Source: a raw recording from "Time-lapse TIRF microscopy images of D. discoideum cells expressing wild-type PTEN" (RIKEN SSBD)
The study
The authors image single molecules of PTEN, a PI(3,4,5)P3 phosphatase that moves between cytoplasm and plasma membrane, in living Dictyostelium discoideum cells. The set has one field each of wild-type PTEN and seven mutants with progressively less positive charge in one helix of the C2 domain, for comparing the variants, plus this close-up.

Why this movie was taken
It is a short excerpt chosen by the authors, apparently for figure panel 5D; its place in the parent recording is unknown. The archive lists the protein as wild-type, but the figure legend does not name the variant. Cells were starved, cAMP-pulsed and overlaid with agarose. PTEN-HaloTag is labelled with tetramethylrhodamine (grey); spots are labelled molecules at or near the glass-facing membrane. TIRF excites only a thin layer by the glass. Single panel, no cell outline visible; 8 frames, 33 ms apart, 0 to 0.23 s. Nominally 0.011 µm per displayed pixel (about 4.6 µm across; unverified). No stimulus, drug or gradient during imaging is recorded. The clip appears contrast-stretched, with background clipped to black and some spot centres saturated, and is enlarged 3x, so dim signals may be lost and brightness is not quantitative.

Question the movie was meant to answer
Where do PTEN spots lie on this patch of membrane, and how do their position, brightness and presence compare from frame to frame?

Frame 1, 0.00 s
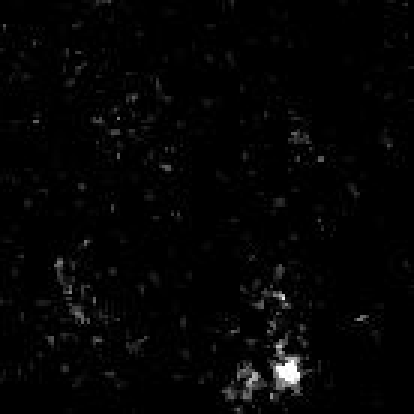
In a crawling Dictyostelium cell, PTEN helps set polarity by removing the 3-phosphate from PI(3,4,5)P3, turning it back into PI(4,5)P2. In other work on these cells, PI3K raises PIP3 at the front while PTEN favours the sides and rear. PTEN can act only while it touches the inner leaflet. It cycles between cytosol and membrane, docking through its lipid-binding N-terminus and its C2 domain, whose basic residues probably help hold it against acidic lipids. Each docked molecule can diffuse sideways, then let go, mostly within about 0.2 to 1 s, though a few percent stay for several seconds (PMC6203803). The experiment asks how long and how freely PTEN stays bound; the wider set tests how much the C2 charge matters.

At this moment one labelled PTEN spot stands out on the patch. It is compact, roughly 0.3 µm across, as expected for a diffraction-limited emitter held at the membrane long enough to register within one exposure. Its centre is saturated, so it could be one molecule or several close together. A weaker, irregular signal about 0.4 µm away may be a second, dimmer PTEN, or the same one moving during the exposure. Two fainter patches, one about 0.8 µm from the spot and one more than 2 µm away, rise slightly above the rest and could be brief or fast-moving PTEN. The other flecks cannot be told from noise. A single frame says nothing yet about motion or dwell time.

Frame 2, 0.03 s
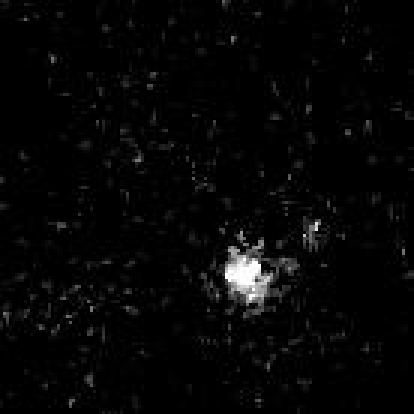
Within one 33 ms step, the PTEN bound at the first site has gone dark, and a bright PTEN spot now sits on membrane about 1.2 µm away, if the nominal scale holds. If a single molecule made this move, it implies a diffusion coefficient near 10 µm²/s. In other work on Dictyostelium, membrane-bound PTEN diffuses at only about 0.01 to 0.8 µm²/s (PMC6203803), so ordinary sliding along the lipid is an unlikely explanation. One PTEN may have let go while another docked, or one PTEN may have released, crossed a little cytosol and rebound, as isolated C2 domains do on supported bilayers (PMC4671060). Bleaching is a less likely cause of the loss, since it ran at only about 0.1 per second in similar imaging (PMC3542079). Fast sliding by a loosely held molecule remains possible, and the next steps will test it.

The new spot is broader, and its dim margin reaches the faint patch that lay between the two sites in the last frame. That overlap leans slightly toward one PTEN on the move during the exposures. A separate dim patch, about 0.9 µm away and off the line between the sites, could belong to the same path or be a second PTEN. The dimmer neighbour seen beside the first spot has gone, which fits a brief contact, motion or noise.

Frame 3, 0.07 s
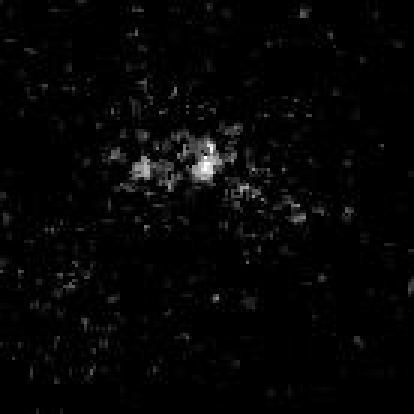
PTEN again fails to keep its place on the membrane for even one 33 ms step. The bright site is back at background, and a dimmer PTEN spot now lies about 1.3 µm away. If this is the same molecule, the step implies a diffusion coefficient near 13 µm²/s, similar to the previous jump.

The signal is also more spread out. The main spot has an irregular lobe, a second weaker spot sits about 0.7 µm to one side, and faint patches trail off on the other side, ending about 0.3 µm from the separate dim patch of the last frame. In all, the signal strings out over about 2 µm. One fast-moving PTEN could spread its photons this way within a single exposure, starting where the trail ends, but two or three molecules touching down briefly would look similar.

Two jumps in a row, with one dominant spot each time and dim signal reaching back toward the previous frame's, make a single loosely held or hopping molecule more plausible than it seemed at first. Independent release with new docking is still possible. Either way, no PTEN has yet dwelt at one resolvable site for two frames.

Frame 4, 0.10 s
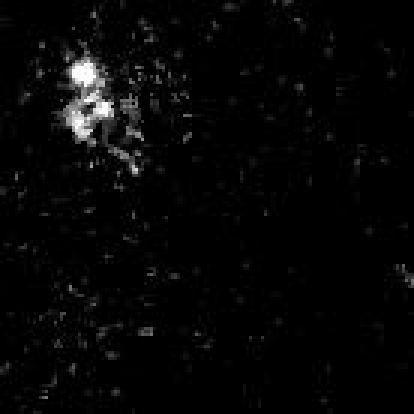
PTEN now seems to combine fast movement with a brief hold within one 33 ms exposure. The last frame's main spot has gone dark. A compact spot has appeared about 1.6 µm from it, and a broken, lobed patch about 0.4 µm beside the compact spot gives at least as much light. A faint, thin trail runs from this patch and ends within about 0.1 µm of the earlier weaker spot. A single PTEN could have started there, moved along the membrane through the patch, then paused where the compact spot lies. That pause may mean firmer docking on acidic lipid, but this is a guess.

This is the third frame running in which PTEN signal reaches back to signal in the frame before, which favours one moving molecule over fresh dockings at random places. The trail cannot separate loosely held sliding from many short hops through the cytosol, since both would blur within an exposure. Two PTEN molecules docking close together would also explain the compact spot and the patch. Measured from the weaker earlier spot, the step implies about 11 µm²/s, and from the main one about 20 µm²/s; both are far too fast for ordinary lipid-bound PTEN.

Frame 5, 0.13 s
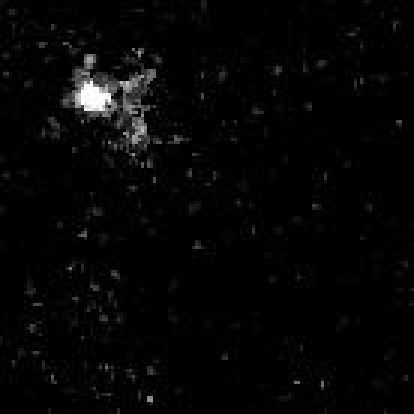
PTEN has now stayed in one small membrane neighbourhood for two frames, the first hint of slower movement. The bright spot lies only about 0.25 µm from the previous compact spot and about 0.2 µm from the lobed patch, and both have dimmed. If it is the compact-spot molecule, the step implies about 0.5 µm²/s, far below the apparent 10 to 20 µm²/s of earlier steps. Even so, that matches the fastest, most weakly bound of three PTEN states seen in other work on Dictyostelium (0.4 to 0.8 µm²/s, PMC6203803), so it need not mean firm docking. One short step can also occur by chance.

Because the new spot sits between the two old sites, either could be its source, and a fresh docking remains possible. Its saturated core cannot show whether one or two PTEN are present. Dim, branched signal 0.5 to 0.6 µm away partly overlaps faint patches from the last frame. If it comes from the same molecule, PTEN roamed well beyond its bright spot during this exposure; it may instead be a second, mobile PTEN.

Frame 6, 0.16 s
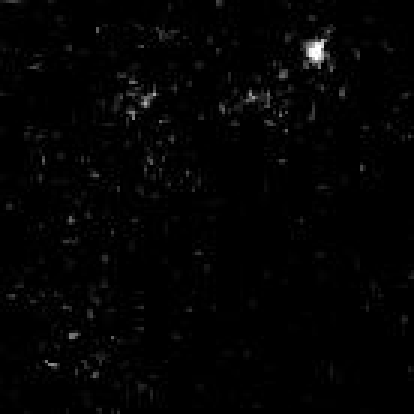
PTEN's apparent stay in one neighbourhood has ended after at most two frames. The bright site of the last frame is back at background, and a compact PTEN spot now lies about 2.5 µm away. If one molecule made this move, the step implies about 47 µm²/s, far too fast for lipid-bound sliding, though one step gives only a rough estimate. A hop through the cytosol, or release of one PTEN and docking of another, could produce it.

Dim patches favour the hop. One lies about 0.2 µm from the earlier branched signal, and others lie about 0.8 and 0.4 µm short of the new spot, so together they mark a broken line from the old neighbourhood to the new site. The patches are weak, with a gap of more than 1 µm between the first two, as expected if PTEN moved fast or partly out of the thin lit layer; a second, mobile PTEN is not excluded.

The new PTEN spot is smaller and dimmer than the last. One molecule that spent much of the exposure travelling and docked only late would look like this, as would a new PTEN docking late.

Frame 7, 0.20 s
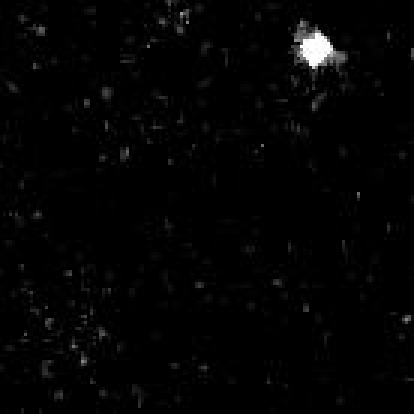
PTEN has now held the same membrane site across two frames, the clearest sign in this clip of firm binding. The spot's centre moved by only about 0.03 µm, too little to distinguish from localization error. That is about what stably bound PTEN does in other work on Dictyostelium, where the slowest state diffuses at only 0.01 to 0.03 µm²/s (PMC6203803), so no special trap is needed to explain it. Its C2 domain and N-terminus may be gripping acidic lipid more fully here, or the molecule may be caught on a partner or an obstacle. One short step can also occur by chance.

The PTEN signal also brightened at least 2.5-fold, its saturated core widening from about 0.15 to 0.3 µm. A molecule that docked late in the last exposure and stayed through most of this one would do this. A second PTEN docking beside it is also possible, given the dim lobe about 0.3 µm away.

The dim patches between the old and new sites have gone, as expected if they marked a passing molecule rather than a second PTEN that stayed.

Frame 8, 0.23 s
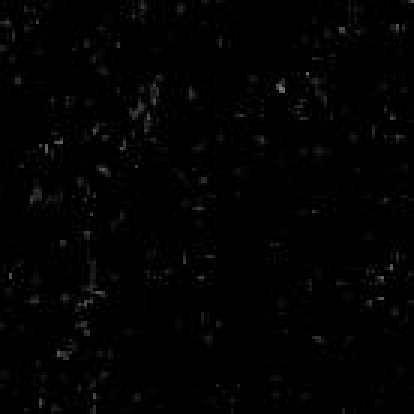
PTEN has lost its hold: the molecule that seemed firmly docked is gone one 33 ms step later, with only background-level signal left at its site. Its stay there lasted about 70 ms at most, and nearer 50 ms if its brightness was steady and the dim start meant late docking. The near-stillness at 0.20 s was therefore brief, and one short event says little about typical dwell time. Release into the cytosol, where PTEN can no longer reach PIP3, or tetramethylrhodamine bleaching would look the same. Release is the likelier if this dye bleached as slowly as in similar imaging, about 0.1 per second (PMC3542079). PTEN could also have sped up, smearing its light below the clipped background.

Complete loss in one step favours a single emitter over the second docked PTEN considered at 0.20 s, though saturation leaves two possible.

This is also the first frame without a dominant spot anywhere on the patch. One main site of signal after another, each linked by dim signal to the last, then none, fits one molecule followed until it left or bleached. Its long jumps still rule against ordinary lipid-bound sliding. The scattered flecks show no convincing PTEN docking.

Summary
PTEN must touch the inner leaflet to turn PIP3 back into PI(4,5)P2, so its brief membrane visits set where it can act. In this clip those visits are short and shift widely. PTEN's brightest spot changed site between 0.00, 0.03, 0.07 and 0.10 s, with separations of about 1.2 to 1.6 µm if the scale holds. It stayed in one neighbourhood from 0.10 to 0.13 s (about 0.25 µm apart), then a spot appeared 2.5 µm away at 0.16 s. There PTEN was nearly still and brighter at 0.20 s, and at 0.23 s no convincing spot remained.

Dim signal in each frame touches or comes within about 0.1 µm of the signal in the next at a low threshold (within 0.5 µm at a stricter one), including across the 2.5 µm step. Random placement of the same signal almost never gives this. The likeliest reading is therefore one PTEN that moved fast, loosely held or hopping through the cytosol, and paused briefly, perhaps as its basic face met acidic lipid. Release of one PTEN and docking of another is not excluded at any step. The frames do not show PTEN's activity, PIP3 or cell polarity.

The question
Partly. Where the spots lie is mostly clear: one dominant PTEN spot in most frames from 0.00 to 0.20 s, at scattered sites across the patch, and none at 0.23 s. At 0.10 s a lobed patch beside the compact spot is about as bright, and at 0.07 s there is a clear second spot. Position persists only at 0.16 to 0.20 s, and loosely at 0.10 to 0.13 s. The dimmer signals are probably motion blur, but may be other molecules. PTEN looks dimmer and spread at 0.07 s and small and dim at 0.16 s, but clipping and saturation prevent counting molecules from brightness. The movie cannot prove that one PTEN links the sites, why it vanished, or which variant this is.

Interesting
1. PTEN's mobility may switch. Apparent diffusion is about 10 to 20 µm²/s up to 0.10 s, 0.5 at 0.10 to 0.13 s, about 47 at 0.13 to 0.16 s, and near zero at 0.16 to 0.20 s. Known bound states span only about 0.01 to 0.8 µm²/s (PMC6203803), so the fast steps would need a looser state or hopping. Confidence is low, as each value rests on one step. Test with faster imaging, sparser labelling and multi-state tracking across the C2 mutants.

2. PTEN nearly stops at one site for two frames, roughly 50 to 70 ms. Such stillness matches the stable state known from other work, but the stay is far shorter than the seconds some molecules last. The stillness is fairly sure, the cause is not. Test whether such stops recur at the same sites or colocalize with a PI(4,5)P2 sensor, and vary laser power to separate release from bleaching.

3. PTEN's dim signals form a chain: each frame's signal begins near where the last frame's lay. Independent docking would not usually give this, so one moving molecule is favoured. Confidence is moderate, because the excerpt was selected, the patches are weak and the clip is compressed. Test with two-colour sparse labelling and the full recording: hopping predicts that same-colour spots follow each other.

